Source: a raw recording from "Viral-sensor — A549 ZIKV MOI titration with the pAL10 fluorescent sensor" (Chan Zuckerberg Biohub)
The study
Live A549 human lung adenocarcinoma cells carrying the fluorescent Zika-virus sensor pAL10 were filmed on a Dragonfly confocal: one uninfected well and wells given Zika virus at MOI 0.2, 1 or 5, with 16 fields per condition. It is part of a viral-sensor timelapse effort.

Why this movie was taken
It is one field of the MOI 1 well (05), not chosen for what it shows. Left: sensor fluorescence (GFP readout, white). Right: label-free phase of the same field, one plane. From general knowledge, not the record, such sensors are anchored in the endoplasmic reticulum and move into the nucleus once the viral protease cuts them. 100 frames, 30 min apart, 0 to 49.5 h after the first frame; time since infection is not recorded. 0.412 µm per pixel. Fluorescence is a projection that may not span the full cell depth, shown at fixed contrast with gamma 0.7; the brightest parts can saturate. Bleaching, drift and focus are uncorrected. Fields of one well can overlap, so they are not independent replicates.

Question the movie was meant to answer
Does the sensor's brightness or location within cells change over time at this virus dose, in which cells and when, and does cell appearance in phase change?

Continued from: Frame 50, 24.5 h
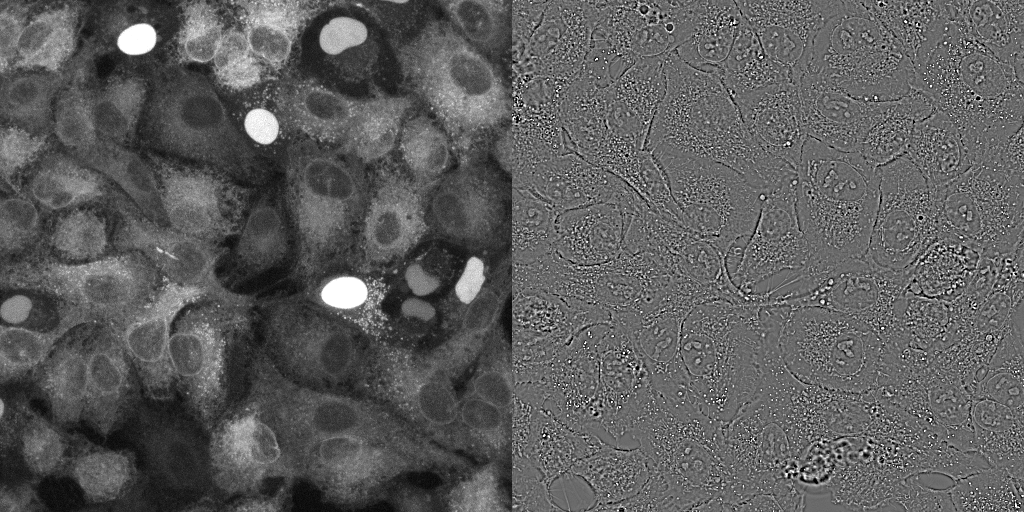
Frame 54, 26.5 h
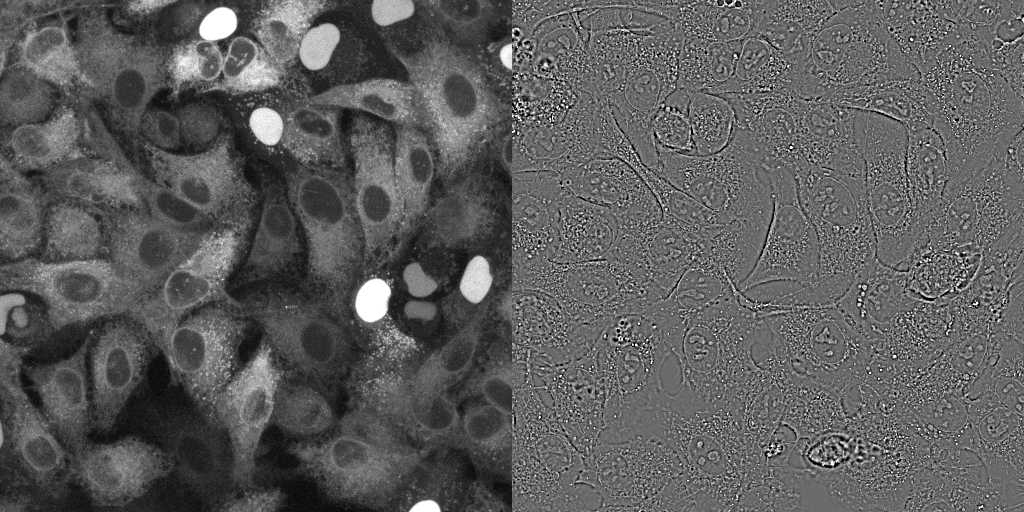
Protease-negative cells are still completing mitosis, while confirmed responders mostly change nuclear shape rather than increase in number. The dim, flat cell beside the upper-central responder rounded by 25.5 h, with dark patches, probably chromosomes, inside its sensor-rich cytoplasm. It was pinching in two by 26.0 h and is now two compact daughters, one already with a darker nucleus, so proximity to an infected cell has not stopped its cycle.

The left-edge responder went the other way: its oval nucleus became a strongly curved band around a dim area between 25.0 and 25.5 h and has stayed so. A perinuclear viral compartment or mechanical folding could explain this. The top responder's kidney-shaped nucleus has partly straightened, and the strip-like nucleus beside the right-hand daughters has widened, weakening compartment and condensation readings respectively. The daughters remain indented, with coarse vesicles nearby in phase, yet intact.

Bright nuclei now at the top, right and bottom edges probably moved in; their onset is unseen. Elsewhere nuclei still exclude pAL10, so clear local spread is not evident.

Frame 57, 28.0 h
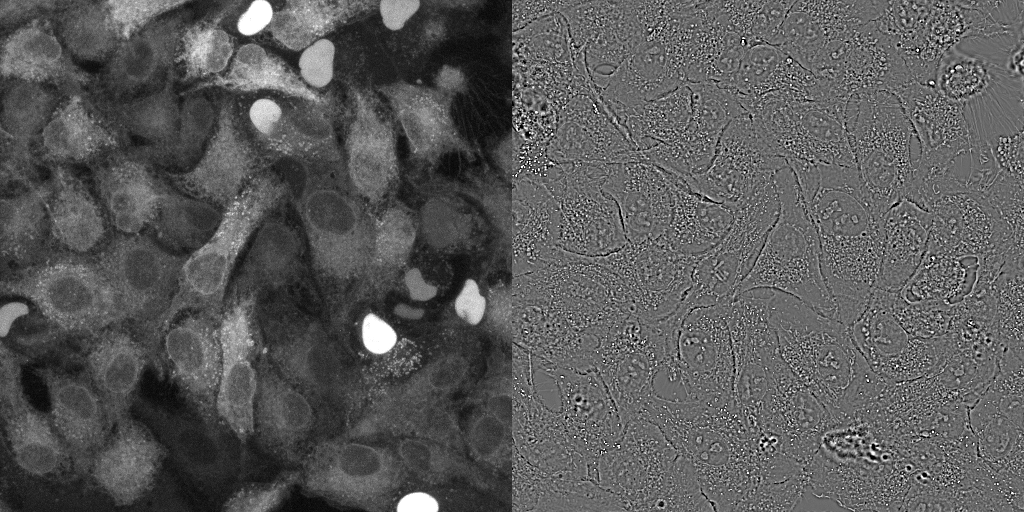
The upper-right protease-negative cell has pulled off the substrate, probably to divide. Its nucleus was still dark and smooth at 27.0 h. By 27.5 h the cell had contracted, with irregular dark patches, perhaps chromosomes, replacing the clear nuclear outline, and it now stands rounded on long retraction fibres beside a reopened gap. Until daughters appear, vacuolation or injury remains possible. The recent pair in the upper centre has respread, confirming another completed division.

Many other nuclei now approach their cytoplasm in brightness at the same time, but this is not persuasive evidence of cleavage: the focal plane probably moved toward the substrate, since retraction fibres are visible while the rounded cell shows only a small cross-section. The new notches and smaller outlines of several responder nuclei may share that cause.

The known responders mostly persist; the first responder keeps its filled nucleus at the top edge, while the most intense responder, on the right, has crept downward and its nucleus has lost its indentation. The right-edge responder has disappeared since 27.5 h, and whether it detached, died or moved out is unresolved.

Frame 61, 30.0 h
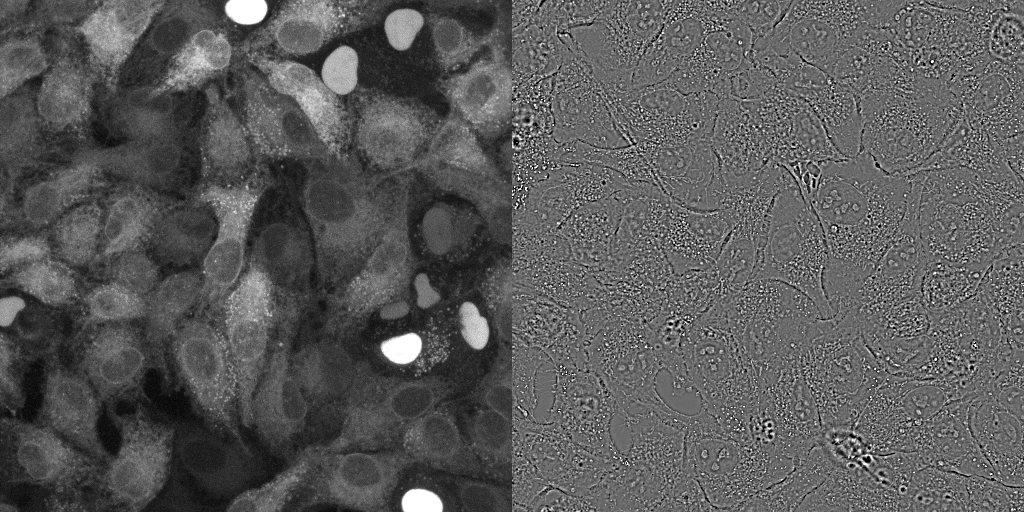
The infected population is changing: one protease-positive cell has slipped out of view, while another may be emerging. The upper-central responder's filled nucleus was intact at 28.5 h, shrank to a fading cap by 29.0–29.5 h and is not visible now, leaving puncta around its neighbour's dark nucleus. That neighbour's dark nucleus had moved up against the shrinking cap, and no coarse debris marks the spot, so the responder has more likely been overridden or lifted out of the imaged plane than ruptured.

Above the two indented right-hand daughters, a dim, flat cell's nucleus now clearly exceeds its cytoplasm. It stayed that way while other nuclei darkened at 28.5 h and 29.5 h, so cleavage is likelier than focus.

The incoming cell's nucleus has pinched into two lobes, from compression, a perinuclear compartment or early fragmentation. The upper-right rounded cell had come down by 28.5 h; a spread cell there has a compartmented nucleus, but division is unresolved. A protease-negative left-hand cell probably divided by 29.0 h.

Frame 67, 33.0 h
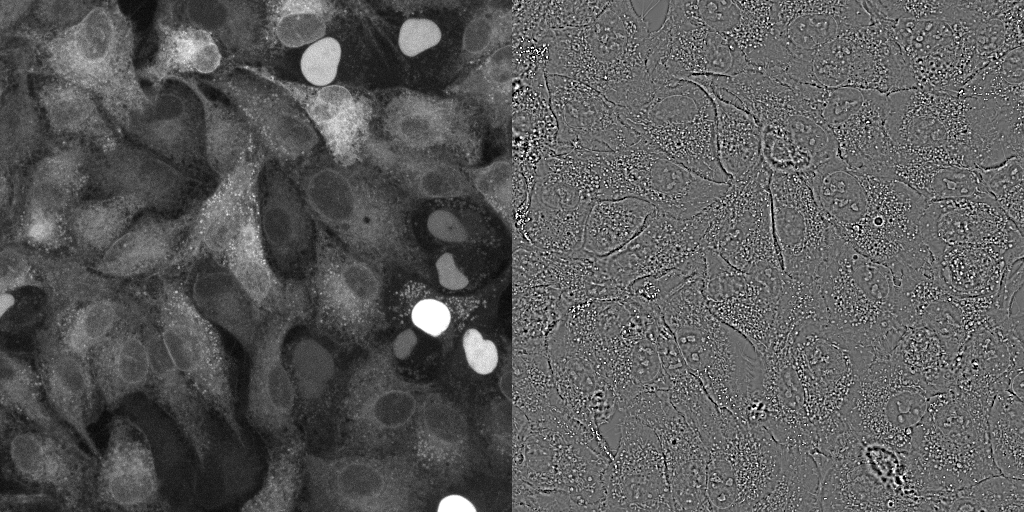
The upper-central responder has apparently died, the second such loss. Its reporter-filled nucleus came back into view beside the same dark-nucleus neighbour at 30.5 h, showing that the cell had only been hidden, and formed a compact, intense oval by 31.5–32.0 h. By 32.5 h that signal had collapsed to small, faint bodies, and coarse, refractile debris marks the spot in phase now. Loss of soluble fragment within 30 min fits membrane rupture, as in the first death. Virus-induced killing is likely, but the pathway is unknown.

Another cell is turning on protease: below the indented right-hand pair, a dim cell's nucleus gradually came to outshine its darkening cytoplasm, consistent with cleavage in a low expresser. The candidate above the pair stays nuclear-bright and has become notched since 31.0 h. The right-hand two-lobed nucleus is now broader and only notched, which argues against fragmentation.

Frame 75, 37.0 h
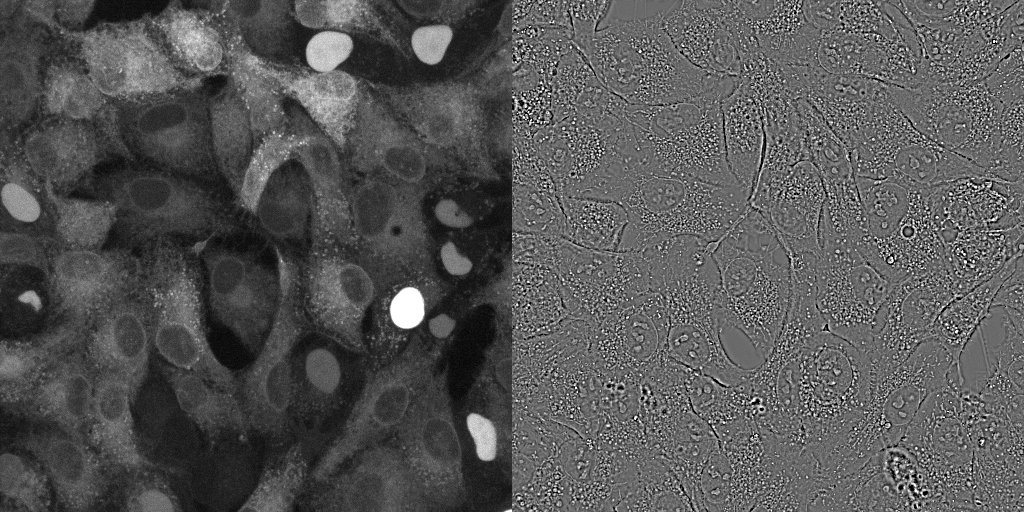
The viral protease remains active in a stable set of cells, and the lower-central cell is now its clearest recent responder. That cell's nucleus barely outshone its ER at 33.0 h, stood out by about 35.0 h and stays bright above a darkening cytoplasm, so released fragment is probably accumulating there. Another filled nucleus entered at the left edge, its onset unseen. Below it, a responder with almost no cytoplasmic sensor has a small, irregular, notched nucleus, suggesting compression or early injury, though its cell persists.

The most intensely nuclear responder on the right drew in its punctate cytoplasm from both sides. Its nucleus, flattened on one face until about 35.0 h, is oval again, another reversible deformation. A gap has opened beside it as neighbours pulled apart.

The sensor-excluding bright central cell also contracted, stretching a long tail that was largely gone by 37.0 h, so retraction is not specific to cleavage. The upper-central corpse faded from phase after 35.5 h, having dispersed, detached or been engulfed.

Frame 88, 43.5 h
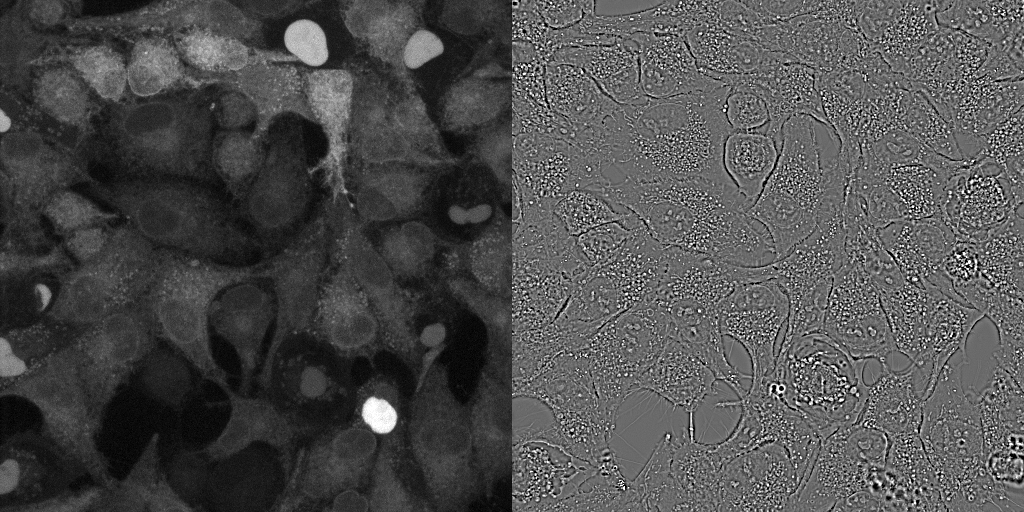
Damage is now becoming visible in cells where the protease has been active. The lower-central responder's nucleus shrank by nearly half, from about 200 to 110 µm², between 37.0 and 40.0 h while staying equally bright, and began to dim only at 43.0–43.5 h. A dim area formed beside it, its cytoplasm darkened, and a ring of coarse vesicles appeared by 39.5 h as the cell rounded. Zika causes ER-derived vacuolation in other work; this could be that or general injury, and further rounding out of focus may explain the late dimming.

The upper indented right-hand daughter kept a filled nucleus until 40.0 h, but by 41.5 h it had vanished, leaving a compact granular body, so death is likely. Its sister, the lower daughter, survives beside the gap with a small, compact nucleus that is no longer indented. The later responder above them persists with a two-lobed nucleus and coarse vesicles. The lower-right edge responder was also lost by 41.5 h, with debris near its last position. The most intense responder, however, migrated downward with its nucleus still filled, so cleavage does not set a fixed time to death.

Protease-negative cells still divide: rounded pairs appeared at the left, upper left, right and, most recently, upper centre.

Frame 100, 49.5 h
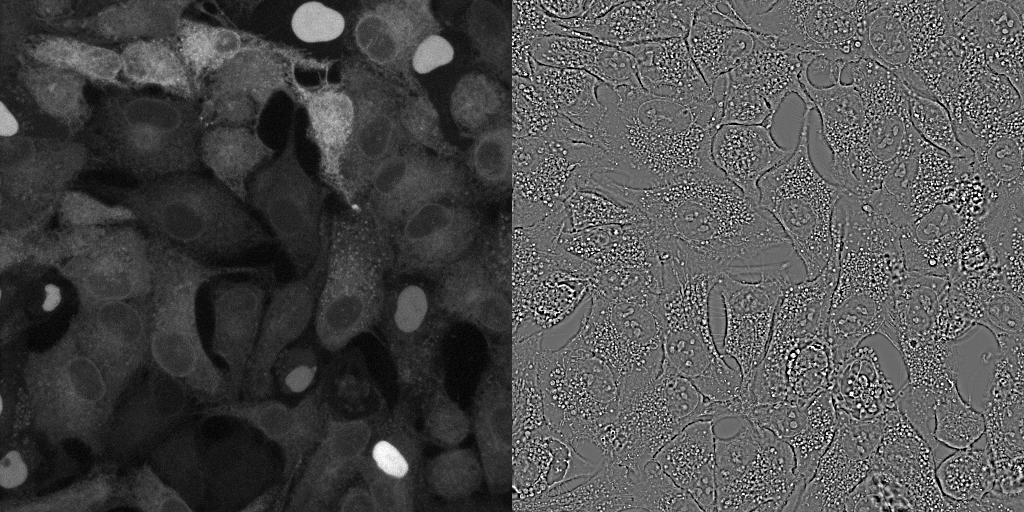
An infected cell has divided: the lower-central responder lost its nuclear outline at 44.0 h and by 44.5 h was a sphere with evenly spread sensor, as expected once the nuclear envelope breaks down; by 45.0 h two bodies had replaced it. Mitotic entry probably explains its last rounding and dimming, but not the nuclear shrinkage and vesicles, which began hours earlier. The daughters are unequal. One regained a compact, reporter-filled nucleus by 46.0 h, while the other holds only dim, broken patches, perhaps from faulty chromosome segregation or early death. Both remain coarsely vesiculated.

To their right, a cell whose nucleus roughly matched its cytoplasm at 43.5 h became clearly nuclear-bright by 47.5 h as its cytoplasm darkened, without rounding, so the protease is still switching on in new cells.

The later responder above the former right-hand pair, with the two-lobed nucleus, faded by 47.5 h and its nucleus then vanished, leaving coarse debris, so it has probably died. The surviving lower daughter of that pair also faded from 47.5 h and is now lost from view, its fate unclear. The most intense responder and the left-hand responder that apparently divided near 23.5 h both persist, and most cells still exclude pAL10 from their nuclei.

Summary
PAL10 reports Zika protease activity. Uncut sensor sits in the ER and outlines dark nuclei; when NS2B-NS3 cuts it, the released fragment gathers in the nucleus. From 0 to about 13 h the A549 cells migrated, divided and closed gaps without convincing cleavage. Mitosis briefly erased nuclear contrast, which daughters regained within one to several hours. The first convincing responses came at about 14–15 h, and several cells had filled nuclei and depleted ER by 17–20.5 h. New responders then appeared sporadically, with clear late onsets near 30, 33–35 and 47.5 h. They remained a minority while sensor-excluding neighbours kept dividing.

Responders' fates diverged. Some lost nuclear signal and left debris or a compact body, near 19.5, 32.5, 41.5 and after 47.5 h, probably through death. The first responder migrated out at the top near 31 h with its nucleus still filled. The most intense one, a bright cell that had crawled in from the left and filled by 16 h, was intact at 49.5 h. Two protease-positive cells apparently divided, near 23.5 and 45 h.

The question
The movie largely answers this for sensor location, which changes clearly: nuclei are dark at 0 and 10 h, whereas a scattered minority are bright above depleted cytoplasm at 20.5, 28 and 49.5 h. An uninfected field kept dark nuclei at every time compared, and a second MOI 1 field showed the same scattered filling, so the change goes with virus. Onsets are staggered from about 14 h. Those nuclei brighten, while median sensor signal across the cells falls by roughly 40% from 18 to 49.5 h. Uninfected fields lose about 20–25%, so bleaching or expression loss explains part of it.

In phase, some responders become coarsely vesiculated or leave debris. Fine texture across the whole field also rises, by about 48% from 18 to 49.5 h here and 36% in the second MOI 1 field, against 12–20% in two uninfected fields. The excess suggests a response to infection reaching sensor-excluding cells too, but crowding differs between wells and granules do not mark individual infected cells. Without virus staining or the infection time, this field cannot give the true latency or infected fraction.

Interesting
1. *Limited spread.* At MOI 1, random uptake predicts about 63% infected cells, yet clear responders stay a minority for over 30 h. Interferon strongly restricts Zika in A549 cells in other work [PMC7290589]; low effective dose or poor sensor sensitivity could also explain this. I am confident of the pattern in this field, not the cause. Test by staining viral antigen in the same cells and repeating with JAK inhibition.

2. *Indented nuclei.* The upper right-hand daughter kept its nucleus indented around a dim compartment for over 20 h until it died, and the left-hand and later right-hand responders developed similar shapes. Other deformations, including the lower daughter's, reversed. Perinuclear replication compartments, known from other flavivirus work [PMC10754076], may cause the persistent form and squeezing the transient one; confidence is low to moderate. Test with dsRNA or NS3 staining and correlative electron microscopy.

3. *Division after cleavage.* Two responders apparently entered mitosis with cleaved sensor. One visible daughter of the first refilled its nucleus by 24 h and was still attached at 49.5 h; the second gave unequal daughters, one with dim, broken patches. Infection therefore permits mitotic entry, at least sometimes, and may impair segregation, as mitotic abnormalities in infected neural progenitors suggest [PMC5180086]. Some sensor-excluding cells also made lobed nuclei, so the viral link is a guess. Test with a histone marker, comparing segregation errors with the uninfected well.

